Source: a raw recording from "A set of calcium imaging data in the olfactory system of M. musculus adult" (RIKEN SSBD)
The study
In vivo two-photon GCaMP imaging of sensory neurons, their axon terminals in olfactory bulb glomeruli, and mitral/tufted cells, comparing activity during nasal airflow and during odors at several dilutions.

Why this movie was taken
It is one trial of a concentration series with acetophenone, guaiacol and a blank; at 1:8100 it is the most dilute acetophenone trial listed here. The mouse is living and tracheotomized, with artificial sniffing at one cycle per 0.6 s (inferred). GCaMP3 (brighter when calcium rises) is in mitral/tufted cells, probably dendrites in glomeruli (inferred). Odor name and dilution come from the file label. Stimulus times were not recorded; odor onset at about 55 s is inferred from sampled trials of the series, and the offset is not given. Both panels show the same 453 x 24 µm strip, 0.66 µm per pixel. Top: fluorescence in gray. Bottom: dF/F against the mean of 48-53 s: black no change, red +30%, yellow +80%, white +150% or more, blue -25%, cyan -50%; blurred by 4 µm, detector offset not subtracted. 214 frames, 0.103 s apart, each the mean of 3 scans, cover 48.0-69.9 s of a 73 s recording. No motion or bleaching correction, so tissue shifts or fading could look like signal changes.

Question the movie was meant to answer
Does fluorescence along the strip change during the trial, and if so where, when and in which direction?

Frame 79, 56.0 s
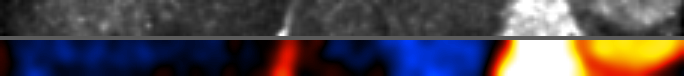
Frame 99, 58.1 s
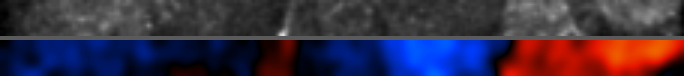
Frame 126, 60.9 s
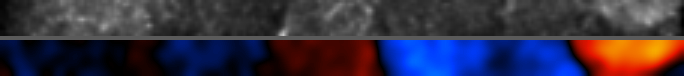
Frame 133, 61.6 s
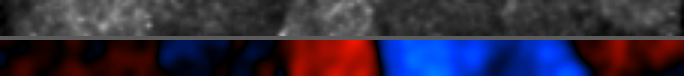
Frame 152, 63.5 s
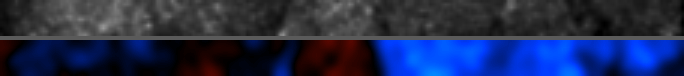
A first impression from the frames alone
One unexcited glomerulus goes silent at odor onset and stays silent, while its neighbour across a dark gap keeps cycling. Seen: the block follows the sniff rhythm until about 55.2 s, turns negative by 55.5 s, reaches 15-20% below rest by 56.0 s and about 25-28% below later. It stays flat to the end, about 14 s. The far half across a sharp border keeps its rhythm and rises above its earlier level after 61.3 s. From the notes: the same tufts rise in the blank and are suppressed at 1:300 and 1:100. Inference: a sign reversal between blank and odor suggests that acetophenone removes an ongoing drive. It could act at the receptor, by antagonism or inverse agonism of airflow-driven or background-driven sensory neurons, as well as through bulb inhibition. Loss of the sniff rhythm fits lost input at least as well as a tonic inhibitory offset, though GCaMP3's weak reporting at low calcium limits this argument.

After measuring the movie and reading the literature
A smell silences one glomerulus after an early blip
In one mouse, in three of three acetophenone trials, one small unit of the smell-processing brain gave a brief early blip and then lost its breathing rhythm until the end of the clip, about 14 seconds later.

What cannot be tested comes first: no airflow, sensory-terminal, glutamate or drug data accompany these movies, so the cause of the silence is inferred. All counts come from one mouse, one trial per dose.

Mitral and tufted cell dendrites in these glomeruli brighten with each artificial breath. In 3 of 3 acetophenone trials, one glomerulus beside the strongest responder loses that rhythm after odor onset and dims until the clip ends. Its rhythm falls to 2-7% of normal in every later window. At 1:8100 its brightness halves in the gray panel, or drops roughly 25-33% by the dF/F colors. It is not silenced in the blank, where it rises and keeps cycling; in the guaiacol trial it bursts, falls silent and restarts at about 68 s. Movement, display limits and bleaching do not explain it, and averaging three scans cannot erase rhythm from one block alone.

Two details of the original description change. The neighbour does not simply keep cycling: its rhythm halves, then overshoots after about 61.3 s, probably odor end. And the silent glomerulus may not be unexcited. In 3 of 3 trials it first rises out of phase, 0.17-0.19 s ahead of the breath clock, by +0.24, +0.37 and +0.46 from low to high dose, against a largest pre-odor deviation of 0.10. Only the two strong early responders show the same. However, its raw peak never clearly exceeds a normal breath, so this is an odd-timed rise rather than proven excitation.

I favour brief drive followed by shut-off, at about 60%. This argues against pure receptor antagonism, which should not first raise the signal. Two measurements go against a simple story of silence caused by prior excitation. Only 5 of 16 excited region-trials end in silence. And a glomerulus with no clear early rise, B, loses 83-87% of its rhythm at the two higher doses, at 1:100 even beyond odor end, though it dims less and recovers. Network inhibition therefore remains at least as plausible as sensory adaptation. Published work points both ways: suppressive mitral/tufted responses vanish when glutamate transmission is blocked, yet usually accompany reduced glutamate.

Suppressed and non-monotonic mitral/tufted glomeruli are known, most closely in PMC11908152. What may be new is the early out-of-phase rise and the loss of airflow rhythm beyond odor end. The probable source paper could not be read and may plot these traces in its Figure 6 supplement. Imaging sensory terminals of this glomerulus through the first odor breath, with recorded airflow, would decide between lost input and inhibition.

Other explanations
1. Inter-glomerular inhibition with no direct drive to E, about 20%. For: unexcited B loses 83-87% of its rhythm at 1:300 and 1:100 and partly outlasts the odor; A and D are damped at onset. Against: the early rise in E in 3 of 3 trials; D rebounds at about 61.3 s while E stays silent.
2. Receptor antagonism or inverse agonism removing ongoing drive (the first reader's reading), about 12%. For: sign reversal against the blank, near-total rhythm loss. Against: a pure antagonist should not first raise the signal with dose, and rhythm loss also follows strong excitation in F and in E under guaiacol. Not excluded: partial agonists, or network effects producing the rise.
3. A shifted ordinary breath, or another unidentified cause of the rise, about 6%. For: raw peak within the normal range. Against: A, B and D stay on their own breath clock in the main trial and no such rise appears in the blank or guaiacol.
4. Focus, bleaching, display floor or scatter, about 2%. Against: checks. Scatter from F would be largest when F is brightest, but E is then below its usual breath.
Untested extension: E may be very sensitive to acetophenone, with the blank line carrying a trace. Against it, F, strongly driven at 1:8100, shows nothing in the blank; solvent, guaiacol traces or a pressure step would also do.

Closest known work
NEAREST, opened: PMC11908152, preprint. Same: selected mitral/tufted glomeruli are suppressed or non-monotonic with odor concentration, and its model gives the highest-affinity inputs purely decreasing curves. Left as possibly new: an early out-of-phase rise before the suppression, and loss of the airflow rhythm beyond the apparent odor end. I read passages, not the whole paper.
PMC8059884 (opened): suppressive mitral/tufted calcium is nearly always accompanied by reduced glutamate; the authors offer sensory adaptation, receptor inhibition or reduced tufted-cell drive. Differs: the input was measured.
PMC8578712 (opened): such suppression survives GABA-B block and disappears with APV+NBQX; supports bulb circuitry.
PMC7335155 (opened): receptor-level antagonism for mixtures, in sensory neurons.
PMC6367436 (opened): strong lateral inhibition from a few unorganised glomeruli.
PMC13116878 (opened): basal glomerular activity partly driven by airflow.
PMC4585128 (abstract snippet only): habituation after prolonged odor reflects reduced peripheral input.
Not open: PMC6474342, PMC3761593, PMC7443284. Lecoq 2009 was seen only as a citation.

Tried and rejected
PROCESSING. Each frame is a mean of 3 scans (0.103 s) and the display is smoothed and gamma-coded. This could blur the onset but not remove rhythm from one block while dimmer blocks keep it. Spline ringing was tested by repeating the jump with linear interpolation and two breath periods, 0.598 and 0.602 s: it stays at +0.24, +0.36-0.37, +0.46-0.47. The clip ends at 69.9 s, so recovery within the trial is unseen; rhythm is present at the start of every other trial.
REJECTED. Tissue shift and display floor. Scatter from F. E leading F in time is not claimed: they agree within about one frame.
WITHDRAWN from my first draft: that silence after excitation is a shared pattern (only 5 of 16 region-trials), and that unexcited glomeruli lose rhythm only partly (B falls to 0.04-0.17 at the two higher doses).
NOT RUN: repeat trials, other mice, sensory terminals, drugs. A check's printout was cut after the first blank region, so its linear-interpolation check covers the three acetophenone trials; blank and guaiacol rest on a check. A check failed and was rerun as a check.

